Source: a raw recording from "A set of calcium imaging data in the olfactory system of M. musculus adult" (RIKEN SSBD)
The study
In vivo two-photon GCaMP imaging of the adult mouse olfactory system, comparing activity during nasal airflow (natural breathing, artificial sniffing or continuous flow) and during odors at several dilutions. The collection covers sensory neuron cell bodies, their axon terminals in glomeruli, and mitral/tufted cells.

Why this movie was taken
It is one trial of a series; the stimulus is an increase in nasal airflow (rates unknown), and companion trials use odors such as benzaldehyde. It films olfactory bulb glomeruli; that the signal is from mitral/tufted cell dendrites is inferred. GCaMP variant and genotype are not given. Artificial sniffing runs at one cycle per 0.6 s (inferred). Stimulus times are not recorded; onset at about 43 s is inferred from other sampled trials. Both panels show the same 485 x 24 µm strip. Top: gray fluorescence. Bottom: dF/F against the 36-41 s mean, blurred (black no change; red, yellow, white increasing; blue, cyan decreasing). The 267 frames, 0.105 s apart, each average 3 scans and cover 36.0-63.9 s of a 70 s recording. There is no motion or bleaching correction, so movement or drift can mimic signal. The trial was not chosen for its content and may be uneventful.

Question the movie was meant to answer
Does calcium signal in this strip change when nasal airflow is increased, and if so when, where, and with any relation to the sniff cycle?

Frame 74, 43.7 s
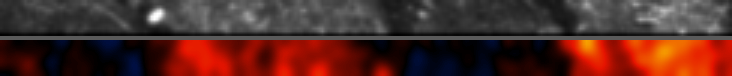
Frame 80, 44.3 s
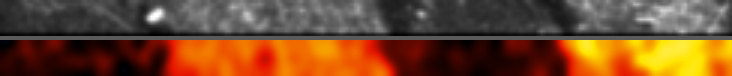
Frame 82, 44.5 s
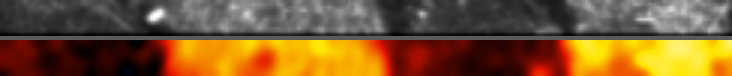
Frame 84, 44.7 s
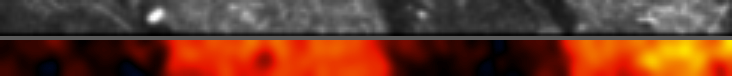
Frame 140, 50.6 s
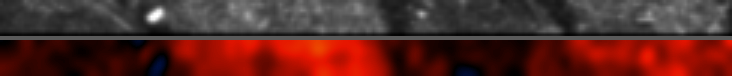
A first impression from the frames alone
Calcium held between sniffs fades much more than the sniff-locked pulses. Seen: troughs fall from about 40-60% above rest just after onset to about 8-14% near 50 s and about 4-7% by 55.6 s, while pulses remain strong (crests 17-28% near 55 s). Known: slow GCaMP decay can fuse pulses, but late pulses clear within about 0.3 s, so indicator decay alone should not hold the early troughs so high. Inference: stronger flow may evoke a tonic component that adapts away and a phasic component that persists, through sensory transduction, presynaptic inhibition or external tufted/mitral plateau potentials. Indicator nonlinearity or an overshoot in the flow itself could also do this.

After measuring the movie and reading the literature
Between-sniff calcium fades, mostly alongside the sniff pulses
When airflow through a mouse's nose was increased once, two patches of its smell centre lit up and then faded; the calcium left between sniffs looked as if it faded far more than the sniff pulses, but much of that difference probably comes from counting from a resting level that already contains sniff activity, leaving a clear extra glow at the start in only one patch.

What cannot be tested comes first: there is no flow trace, no measured indicator response and no second airflow trial. The cause is therefore inferred from one trial and two regions.

Two stretches of the strip, probably two glomeruli, brighten when nasal airflow rises, pulse at the 0.60 s sniff period and fade. The first reader's numbers hold in both: troughs fall from 33-52% to 5-8% while late crests stay at 21-27%. Motion and bleaching do not make this pattern.

The biological reading depends on where zero lies. Both regions already pulse with each sniff before the step, so the dF/F baseline contains sniff-driven calcium. After offset both fall 9-12% below it and pulse less. Baseline, late and post cycles share one line of pulse size against cycle mean, reaching no pulsing near -23% (L) and -26% (R). R's floor shifts between -24 and -32% with the cycles used. Counted from the floor, troughs fall about two-fold and pulses about 1.4-fold. Much of the apparent dissociation thus comes from the chosen zero.

A residue remains in the first 2-3 s: the mean is higher than pulse size predicts, by 10 points in L and 21 in R. Against a simulated single linear component, R's excess is never matched (0 of 500) and L's is borderline (P = 0.04). The onset effect is firm in one of two regions.

A single adapting sniff-patterned input with a fitted decay of 0.33 s reproduces crests and troughs closely without a tonic term. This meets much of the first reader's condition for refutation, though the indicator response was fitted, not measured. Saturation improves both fits more than a seconds-long tonic term; constant phasic plus decaying tonic is clearly worse. Against this reading, a 0.3 s transient beats saturation in L, injected tonic signals are only weakly detected, and linear fits worsen if the floor is held at -12%. A modest tonic component, flow overshoot or briefly wider pulses all remain open.

In the one odor movie, the left region diverges similarly (mean 3.2-fold, pulses 2-fold), while L grows and then holds. So the divergence is neither special to airflow nor fixed for L. L's line predicts its baseline and early odor cycles but overestimates later pulses (ratio 0.23 to 0.18), so the relation is not constant.

Adapting and tonic inhalation-linked signals are published for odors (PMC8059884), and sniff-locked airflow responses are known. The likely source paper could not be read. This is ordinary adaptation with an unresolved onset excess.

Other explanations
1) A genuine tonic component adapting over 1.5-4 s (about 0.25). For: R's early excess (0 of 500 null runs as large) and a similar divergence in an odor-driven region with little baseline pulsing; a tonic term improves R by about 10 BIC. Against: it gains nothing in L (490.9 vs 491.1), and saturation does better in both regions. L's best tonic term lasts 0.3 s, more an onset transient than a held level. Constant phasic plus decaying tonic is much worse (552 vs 491; 517 vs 464). Injected tonic of scale 10, 20, 40 would raise excess DC to about 6, 11, 19, so a small one in L would go unseen.

2) Pulses briefly wider at onset (transduction, plateau potentials): BIC 488 (L), 452 (R). Not separable from saturation at 0.105 s sampling.

3) Flow overshoot or altered flow waveform at onset. No flow record; untestable.

4) Slow indicator tail: helps L (476), not R (475 vs 464). The fall below baseline about 1 s after offset argues against a long tail.

5) Motion or bleaching: rejected.

6) Processing: averaging three scans and smoothing act equally on early and late cycles, so they do not create the change. The excerpt and dF/F baseline choice do inflate the apparent trough fall. Trend correction over 1.2 s adds a bias of only about 2 points to the early excess (noiseless simulations).

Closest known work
Nearest: PMC8059884 (passages read). Glomerular glutamate and calcium signals over successive inhalations are adapting, facilitating or suppressive, with respiration-coupled and tonic components. Same: adapting signals plus inhalation transients. Differs: odor; no separate decay of crest and trough in the passages read. Left as new: only that a similar pattern follows an airflow step (1 trial, 2 regions), with an onset excess clear in 1 of 2.

PMC5719977 (passages read): mitral cell calcium falls to about 50% of peak by 15 s of continuous odor; somata.

PMC4585128 (passages read): odor habituation attributed to peripheral sensory-neuron adaptation.

PMC3027679 (passages read): nasal airflow without odor gives respiration-related mitral/tufted firing in rat; electrophysiology.

PMC7378796 (passages read): sniff-locking without odor with GCaMP6f; quotes a decay of about 150 ms, shorter than the 0.33 s fitted here.

PMC13116878 (passages read): nostril plugging lowers basal glomerular calcium, in line with a baseline containing airflow-driven activity.

PMC6597857 (passages read): clean-air responses sparse with artificial inhalation.

PMC8474650 (passages read): bulbar contribution to odor adaptation.

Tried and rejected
Motion, bleaching and colour-scale distortion as causes. Constant phasic plus decaying tonic drive. First model fits discarded as unconverged because nested models fitted worse than their parent; redone in a check. Whole-trace fits have little power against a tonic term. The line-fit intervals for early excess proved too narrow against simulated nulls, so an onset excess in L is no longer claimed as firm. A line fixed for L across both movies was tried and fails after about 46 s of the odor movie.

